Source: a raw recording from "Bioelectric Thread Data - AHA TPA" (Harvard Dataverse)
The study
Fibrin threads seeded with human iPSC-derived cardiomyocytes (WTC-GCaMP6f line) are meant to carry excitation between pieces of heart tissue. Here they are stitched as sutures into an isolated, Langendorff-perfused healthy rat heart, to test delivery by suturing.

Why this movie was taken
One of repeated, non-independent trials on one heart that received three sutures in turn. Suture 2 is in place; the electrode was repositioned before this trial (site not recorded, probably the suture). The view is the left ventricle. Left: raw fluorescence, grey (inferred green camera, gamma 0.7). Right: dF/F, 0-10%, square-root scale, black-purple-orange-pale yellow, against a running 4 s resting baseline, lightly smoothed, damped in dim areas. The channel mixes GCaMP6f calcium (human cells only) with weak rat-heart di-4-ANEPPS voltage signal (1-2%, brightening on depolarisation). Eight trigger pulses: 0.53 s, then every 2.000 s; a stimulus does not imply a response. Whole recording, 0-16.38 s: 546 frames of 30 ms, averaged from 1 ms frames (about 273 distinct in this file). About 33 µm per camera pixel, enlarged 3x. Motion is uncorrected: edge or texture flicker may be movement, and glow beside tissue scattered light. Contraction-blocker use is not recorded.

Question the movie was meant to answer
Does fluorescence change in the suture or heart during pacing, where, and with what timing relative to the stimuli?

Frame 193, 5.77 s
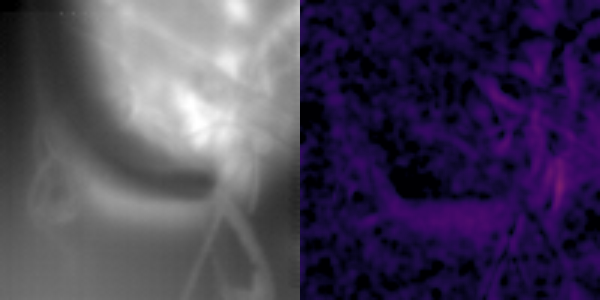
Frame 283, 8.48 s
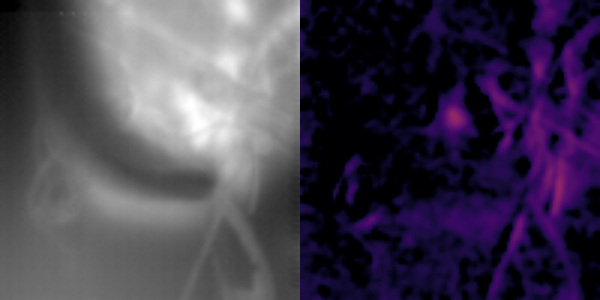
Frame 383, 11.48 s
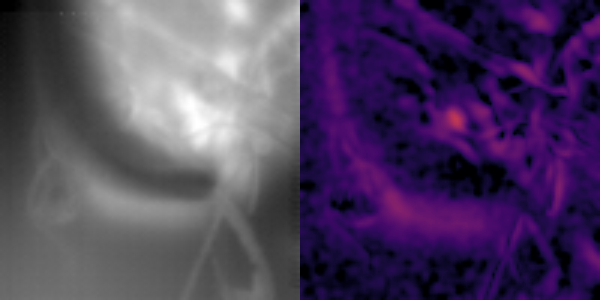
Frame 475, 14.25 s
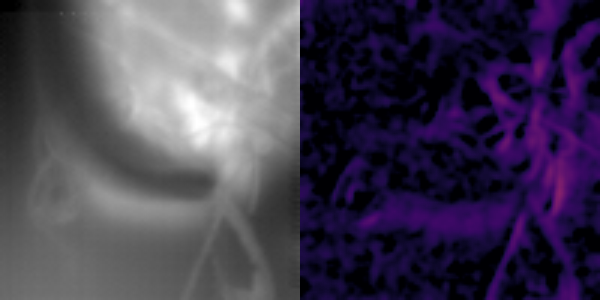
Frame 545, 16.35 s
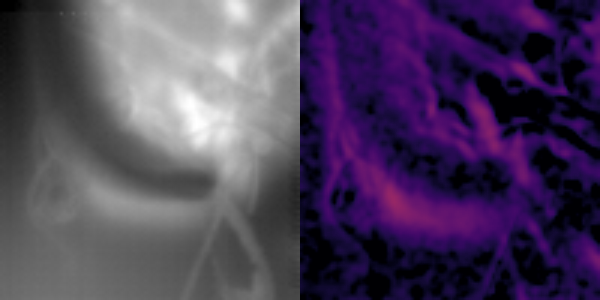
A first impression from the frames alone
A fixed wall patch fires three slow, unpaced transients while the rat wall beats about ten times faster. Seen: the same spot lights at about 7.75-9.0, 11.0-12.1 and 14.4-15.6 s. It keeps its place in the close-ups at 7.93, 8.39, 11.48, 11.66 and 14.94 s, even across the posture jump near 11.7 s that rearranges the neighbouring strands. Onsets fall about 1.2 s after pulse 4, 0.5 s after pulse 6 and just before pulse 8. Known: GCaMP6f transients in iPSC-derived cardiomyocytes last hundreds of ms, while a rat action potential is far shorter. Inference: a small group of human cells, probably buried, fires on its own rhythm inside a beating host, neither paced by the electrode nor entrained by the heart. No thread is visible at the site, so cell identity is unproven.

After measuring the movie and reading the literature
Isolated cell islands fire alone in heart wall
In one rat heart stitched with a thread of human heart cells, a tiny spot in the wall gave slow flashes that followed neither the electrode nor the visible thread, as expected of stranded human cells firing on their own, although the cells' identity and full independence from the heartbeat were not proved.

What was not tested comes first. No human marker, calcium-insensitive channel or pre-suture movie was available, so human identity is inferred. Freedom from the heartbeat was tested and not settled.

The spot is real. In movie 015 three of three reported flashes are present in the raw fluorescence: about 4% bright, about 0.7 s wide, at 8.16, 11.43 and 14.79 s, while the wall beats every 0.336 s. The display's dF/F, running baseline and smoothing did not create them, because I measured the left raw panel against a surrounding ring. Averaging to 30 ms frames (effectively perhaps 60 ms) cannot create transients this long, though it blurs their onset. The view is a surface projection, so depth is unknown.

Movement was the main danger, since posture jumps every 8 s shift textured spots. With jumps excluded, none of 780 wall sites away from the patches, over movies 015-017, showed a 2% event, and the patches did. One drifting speck does cross the field, but the patches keep their place.

The spot fires in five of six movies counting 015: full-size in 015, 016 and 017 (10 events), and only weakly in 013 and 014. Full-size firing thus appears only after the electrode was repositioned, which might matter. A second patch, overlooked before, fires once each in 014, 015 and 017.

Three drivers were tested. The stimulus: 13 large events show no phase preference (p about 0.89). The visible thread: 0 of 15 first-patch events begin within 0.35 s of one, and in 015 the thread is silent, whereas a wall site of the thread passes the same test (7 of 12). As chance would give only about one coincidence, this excludes regular coupling, not rare coupling. The host: nine events lean towards one beat phase (p 0.07), so occasional triggering remains possible.

The best explanation is a small island of human cardiomyocytes near the needle track, firing by itself. Shearing, named as a challenge in the record, could have left it there; that mechanism is inference. A continuous thread path to the patches is not shown, and activation order along the thread differs between trials.

This is a known kind of behaviour. Acute human mini-tissues in rabbit heart fire at 0.34 Hz, about ten times slower than the host, with intermittent entrainment (PMC12477673). Uncoupled, sometimes fragmented human patches are known on rat hearts (PMC4498815). What remains new is narrow: two tiny, apparently separate firing sites near one freshly sutured thread, in one heart.

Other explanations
1. Movement or posture: about 2%. Excluding jumps leaves 0 of 780 far wall sites with such events in 015-017, while the patches stand out. Two of ten large patch-1 events (015 at 11.43 s, 017 at 11.40 s) peak near a jump but half-rise before it. 
2. Drifting debris: about 2%. One moving dot exists; the patches recur at fixed places. 
3. Slow calcium in rat cells: about 3%. The rat cells carry no GCaMP. 
4. Human cells sometimes triggered by the host (field effect or stretch): about 25%. Phase clustering is p 0.05-0.07; irregular patch-1 intervals of about 2.3-6.2 s argue against a fixed ratio only. 
5. Non-myocyte human cells: under 5%. The threads hold 5% fibroblasts; whether these carry GCaMP is not stated. 
6. Still joined to the thread, with conduction block: about 20%, overlapping the main explanation; unlikely as regular coupling (0 of 15), not excluded anatomically. 
7. Firing provoked by electrode repositioning: possible for the full-size events (10 after, 0 before), untested.

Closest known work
Nearest: PMC12477673 (opened at passages). hiPSC-CM mini-tissues acutely placed under the epicardium of Langendorff rabbit hearts, spontaneous rate 0.34 Hz, about ten times slower than the host; entrainment in 1 of 9 non-contracting and 5 of 6 contracting hearts. Same: acute graft, rate ratio, activity at its own pace. Differs: rabbit, Cal520, one deliberate 50,000-cell graft. Left as new: the sutured thread in rat and two tiny separate sites near one stitch. 
PMC4498815 (opened at passages): GCaMP3 epicardial patches on rat hearts at 4 weeks, uncoupled in 6 of 6 patches, 68 beats/min; one had distinct sub-regions, attributed to likely fragmentation. Differs: 4 weeks, epicardial; detected intramyocardial grafts coupled 1:1. 
PMC6004416 (opened at passages): hPS-CM on fibrin microthreads beat at 0.8-1.1 Hz in culture; no heart delivery. 
PMC5003011 (opened at passages): hMSC-seeded fibrin sutures in rat infarct, cells found beside the suture; not excitable cells. 
PMC7523067 (not opened; search result only): voltage-dye mapping of hESC-CM grafts.

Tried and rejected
Peak-finding without averaging out the beat mostly picked up host beats at patch 2; replaced. Events under 0.5%, apparently from the ring, were not counted. A wall scan without excluding posture jumps flagged 28 of 317 sites, including the patches and their edges; redone with jumps excluded. Locking to the stimulus and regular coupling to the limb were rejected; host locking is undecided. My earlier wording that the thread runs towards the patches is narrowed: the limb leads the wall site in 013 and 014 (2 of 2), but the wall site leads in 016 and 017 (4 of 4), with weak signal between them in 016, so a continuous path to the patches is not shown. The sub-patch claim is demoted to a possibility.

